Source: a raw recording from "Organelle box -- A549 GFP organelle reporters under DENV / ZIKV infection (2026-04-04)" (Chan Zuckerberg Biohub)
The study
Live human A549 lung adenocarcinoma cells, each well carrying one GFP-tagged organelle marker, were imaged in 3D every 6 h on a spinning-disk confocal under three conditions: uninfected, Dengue-virus-infected or Zika-virus-infected. With this marker there is one well per condition.

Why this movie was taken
It is one of 8 uninfected control fields from well C1, a comparison for infected wells C2 (Dengue) and C3 (Zika). Nobody chose it for what it shows. Two grey panels show the same field. Left: GFP-tagged NCLN, an endoplasmic reticulum marker, as the archive's maximum projection, which may not span the cells' whole depth; gamma 0.7, fixed contrast, and the brightest parts can saturate. Right: label-free phase reconstructed from brightfield, one plane. There is no nuclear or infection channel. Scale 0.352 µm per pixel. Five frames, at 0, 6, 12, 18 and 24 h after the first; zero is the start of filming, a few hours after virus was added to the infected wells. Cells can move, divide or detach unseen between frames. Bleaching, drift and focus are uncorrected. Fields of one well may overlap and are not independent replicates.

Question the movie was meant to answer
Without virus, how do the NCLN signal and the cells' number, shape and arrangement compare across 24 h, and does anything change?

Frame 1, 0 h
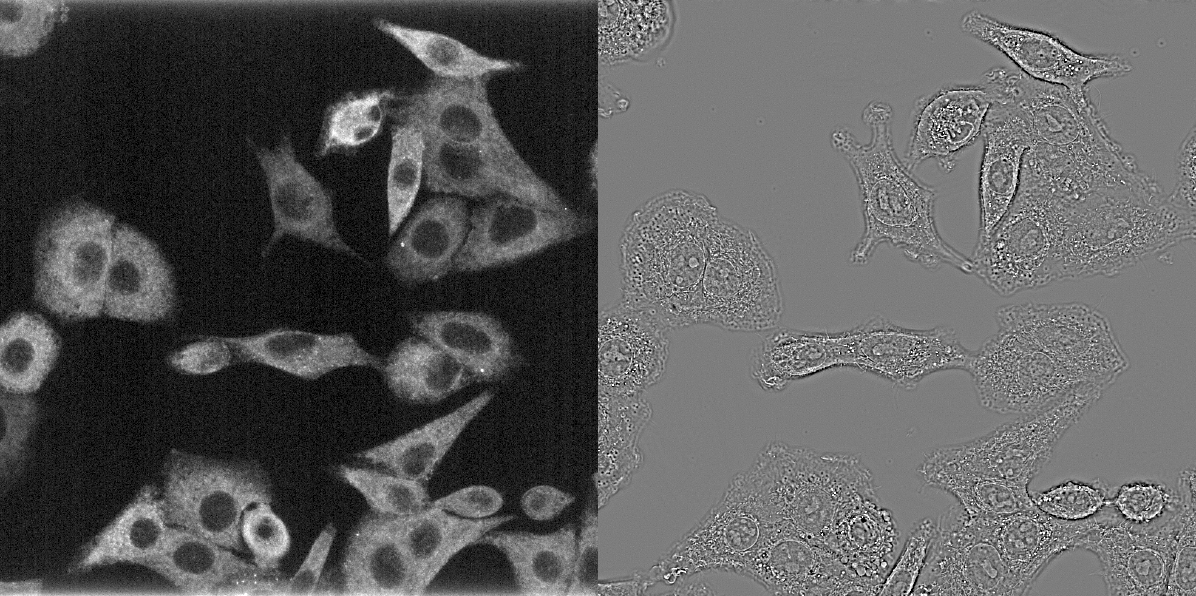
These A549 cells, an epithelial line from a lung adenocarcinoma, carry GFP on NCLN (nicalin), an ER membrane protein. In other work, nicalin joins TMEM147 and NOMO in a complex that works with the Sec61 translocon in making multi-pass membrane proteins [PMC7505659]. Dengue and Zika viruses make their own multi-pass polyprotein at the ER and fold its membranes into replication sites [PMC6521869], so this uninfected field shows how much the ER marker and the cells vary without virus.

The cells now form a subconfluent culture, about 30 in view, covering roughly half the substrate. They lie as small islands, several of them linked by thin processes: the long middle cell touches the pair beside it, and a spindle cell from the lower sheet reaches up to the same pair. NCLN fills the cytoplasm and leaves the nuclei dark, with a faint rim around some, as expected for ER continuous with the nuclear envelope; individual tubules are not resolved. Flat, spread cells look dimmer than spindle-shaped or compact ones. Their ER may be less densely packed or expression may differ; a maximum projection does not simply add up depth. The brightest compact cell, in the upper cluster, contains two dark ovals that could be nuclei or vacuoles. Low in the field, two compact cells joined by a thin bridge in phase may be recent daughters. A few cells hold bright NCLN puncta of unknown identity, so puncta alone would not indicate infection.

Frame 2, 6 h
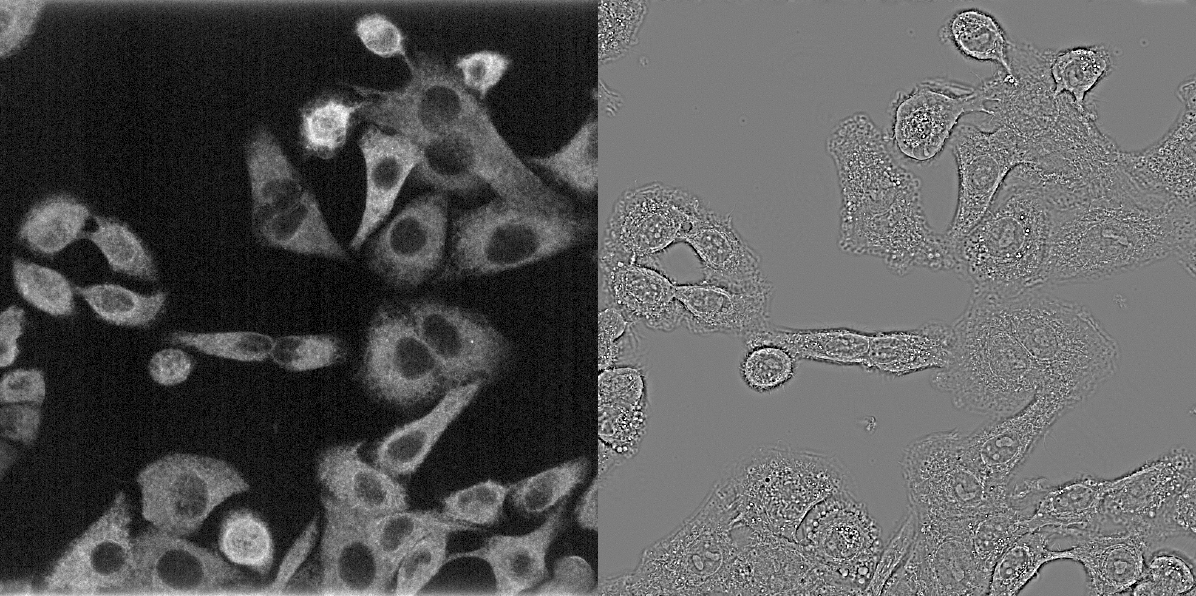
The uninfected culture is proliferating: several cells have probably divided, though mitosis itself fell between frames. Where two broad, flat neighbours lay on the left, four smaller cells now surround a gap, most simply two pairs of daughters, although an edge cell could have migrated in. The long cell in the middle is replaced by two abutting cells with nuclei near their shared border, and the top spindle cell by two compact ones. The flattened cell beside the brightest one had a single nucleus at 0 h and now shows two dark ovals, matched by two nuclei in phase, so it too has probably divided, leaving either closely apposed daughters or one binucleate cell. The earlier compact pair low in the field has elongated and spread, supporting the daughter-cell reading.

The small cell beside the long one has rounded up, and its NCLN is mottled with no clear nuclear void; it may be entering mitosis or losing adhesion.

NCLN keeps its cytoplasmic, nucleus-excluding pattern in spread cells. The two compact cells at the top are brighter than their presumed spindle parent, so compaction may concentrate ER without infection. The small cell, however, rounded without brightening, so shape alone does not set the signal.

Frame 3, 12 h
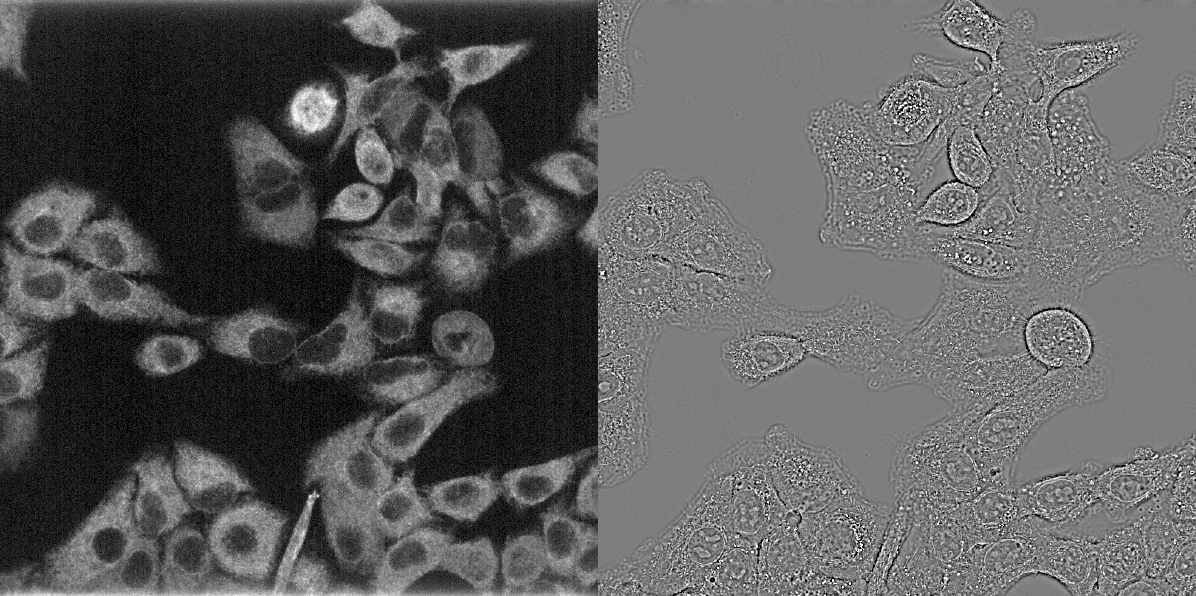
The uninfected culture keeps proliferating and closing its gaps. Below the upper cluster, one smoothly rounded cell has NCLN around a small, irregular dark centre, probably mitotic ER excluded from chromosomes and spindle; it is no brighter than its spread neighbours, so rounding alone does not raise this signal. Where a spindle cell stood among broad, flat cells, several smaller, overlapping cells now crowd together. Two compact neighbours there may be new daughters, though migration probably contributes too. The four cells on the left have spread into contact, sealing the space between them. A compact, bright cell in the lower-left island has flattened and its NCLN has dimmed by about 40%.

The small round cell beside the long pair has flattened again with a clear nucleus and no obvious sister, weakening the mitosis reading: adhesion was probably loosened temporarily. The brightest cell keeps a compact NCLN body, but in phase it is coarsely granular with a thin attached margin, unlike the smooth mitotic cell. The adjacent flat cell keeps its two dark ovals, consistent with two nuclei or closely apposed daughters.

In the upper cluster, round phase granules have newly appeared across one dim, flat cell, without matching bright NCLN; they are probably droplets or vacuoles, or debris lying on it.

Several cells now concentrate NCLN on one side of an off-centre nucleus, so juxtanuclear ER asymmetry also occurs without virus.

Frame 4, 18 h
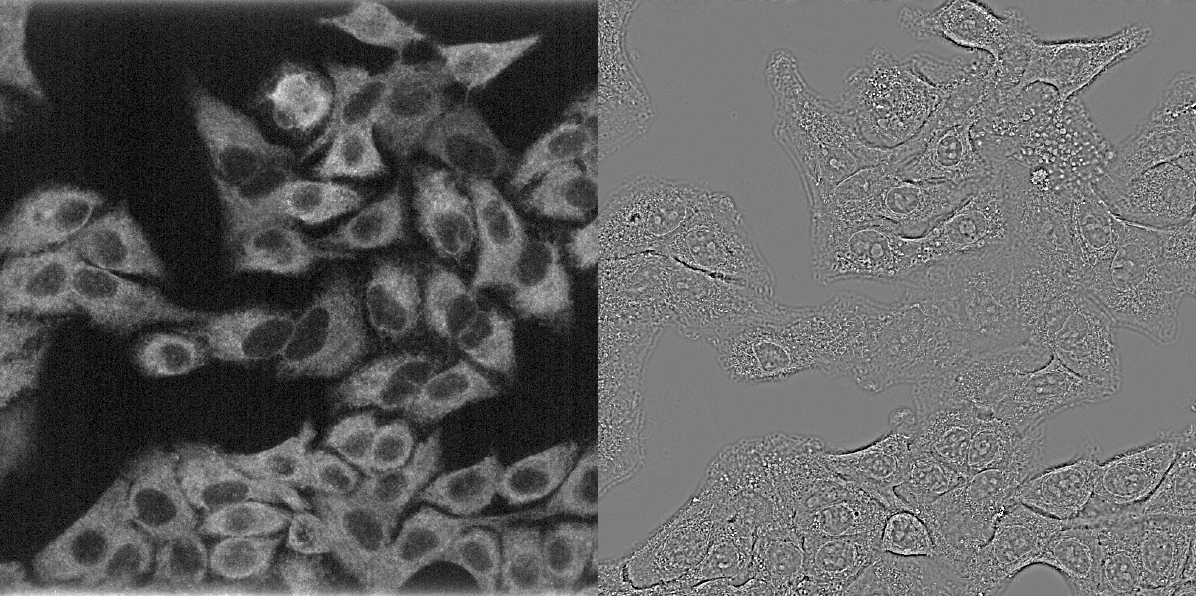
The uninfected cells keep dividing and re-spreading. Where the smoothly rounded cell stood at 12 h, two flattened cells now lie with their nuclei almost touching; they are most simply its daughters, which supports the mitosis reading. NCLN again fills their cytoplasm, brighter than in the round cell, and faintly rims the nuclei, as expected once the envelope re-forms from ER. The two compact neighbours below the brightest cell have also flattened and dimmed modestly, by about 15%. Another closely apposed pair at the top of the lower sheet may be new daughters.

The brightest cell is spreading: its NCLN body has widened and gained a ragged fringe, while its mean signal has dropped by about a quarter to a third. Area grows as brightness falls, so much of the change may be the same ER thinning out over a wider cell rather than marker being lost. Beside it, the flat cell with two dark ovals has extended a broad lamella into free substrate.

The round phase granules persist over the dim, flat cell in the upper cluster and now cover more of it, with a dense clump at its edge. They still lack matching bright NCLN, so they are probably droplets, vacuoles or overlying cell debris rather than ER bodies.

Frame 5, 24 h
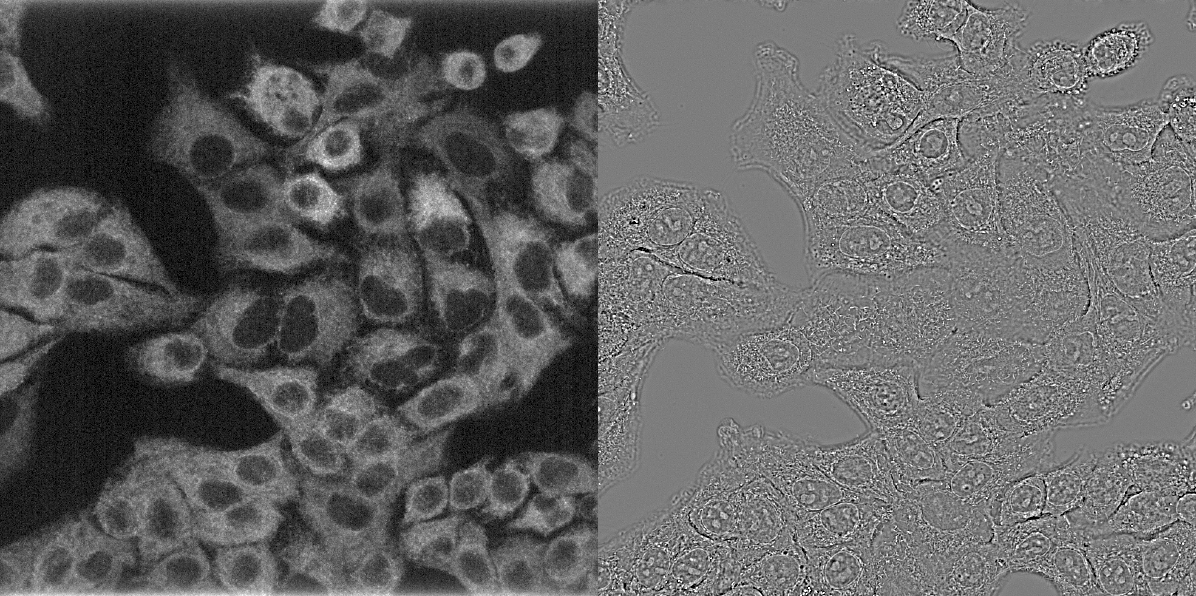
The uninfected cells are still proliferating and joining their islands. Near the top edge, two small separate cells occupy the place of one spindle cell, and a compact pair replaces its neighbour; both are probably daughter pairs, with mitosis unseen. Low in the field, a row of compact cells has replaced broader ones, consistent with further division and crowding. More cells now fill the notch between the middle island and the lower sheet, broadening a contact that was already there; cells cover nearly four-fifths of the substrate.

The two closely apposed nuclei in the flat cell have moved apart, from about 11 to 19 µm, and now lie in separate cells, so they belonged to neighbours, probably daughters of the single flat cell seen at 0 h. The once-brightest cell has stayed spread and dimmed further, so it no longer stands out. Its NCLN is pocked with several dark holes, probably vacuoles displacing ER, perhaps under stress. The two cells below it are compact and brighter again, so their flattening was reversible. The phase granules have largely gone while the dim cell beneath persists; shedding, clearance or a change of focal plane could each explain this.

One central cell concentrates NCLN strongly on one side of its nucleus and is now among the brightest. Across 24 h, the marker otherwise stays cytoplasmic and nucleus-excluding: cell number and packing change more than ER pattern.

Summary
Uninfected A549 cells divide, spread back onto the substrate and fill the spaces between their islands, keeping NCLN in an ER that surrounds the nucleus. At 0 h they covered about half the substrate, as islands partly linked by thin processes. By 6 h likely daughter pairs had appeared, including two abutting cells in place of the long middle cell and two nuclei where one flat cell had one. At 12 h the left-hand gap had closed and one round cell looked mitotic; by 18 h two flattened cells with nearly touching nuclei stood in its place. By 24 h the contact between the middle island and the lower sheet had broadened, and new compact pairs suggested further division.

NCLN stayed cytoplasmic and left the nuclei dark. Several compact cells dimmed as they flattened, and two of them brightened again when they re-compacted. Shape alone does not set brightness, though: the 12 h round cell was dimmer than its likely daughters, and another cell rounded without brightening. A maximum projection does not sum depth, so denser ER, more out-of-focus light and expression differences are all possible.

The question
The movie answers the question partly. Comparing 0 and 24 h, cell number about doubles, from roughly 30 to just over 60 by eye, and cell cover rises steadily from about 49% to 78%. Division probably accounts for much of this, but cells also cross the field edges. Cover also rises in three other fields of this well, one of which overlaps this one. Single spindle-shaped and broad cells give way to more closely packed cells, through 6, 12 and 18 h, though free substrate remains. NCLN's basic pattern is stable in all five frames, and mean signal per cell-covered area changes by less than 10%; more cells carry signal at 24 h, without a general rise. Brightness, puncta and one-sided ER vary between cells without virus. Without cell-by-cell segmentation, nuclear labelling or bleaching correction, small changes remain undetermined, and one field cannot establish an infection effect.

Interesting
1. The middle pair keeps its nuclei beside the shared border from 6 to 24 h, if these are the same cells. Sister cells may retain a common polarity or be slow to recentre their nuclei. I am moderately sure of the pattern but not the cause. Labelling nuclei, centrosomes and membrane with imaging every 10 min would test it.

2. The cell that is brightest from 0 to 18 h spreads and dims after 12 h, and has several dark holes in its NCLN at 24 h. Its area grows as its mean signal falls, so the same ER may be thinning over a wider cell; vacuolation, stress and bleaching could contribute. The spreading and dimming are clear; the cause is a guess. Lysosome, lipid and viability dyes, an ER-stress reporter and full 3D stacks would separate these.

3. NCLN gathers on one side of some nuclei at 12 h, and strongly in one central cell at 24 h. This could be polarised ER, locally thicker cytoplasm or marker accumulation. The asymmetry is clear; its cause is not. Comparing NCLN with a second ER marker, a cytosolic volume marker and Golgi in full 3D stacks would test it.

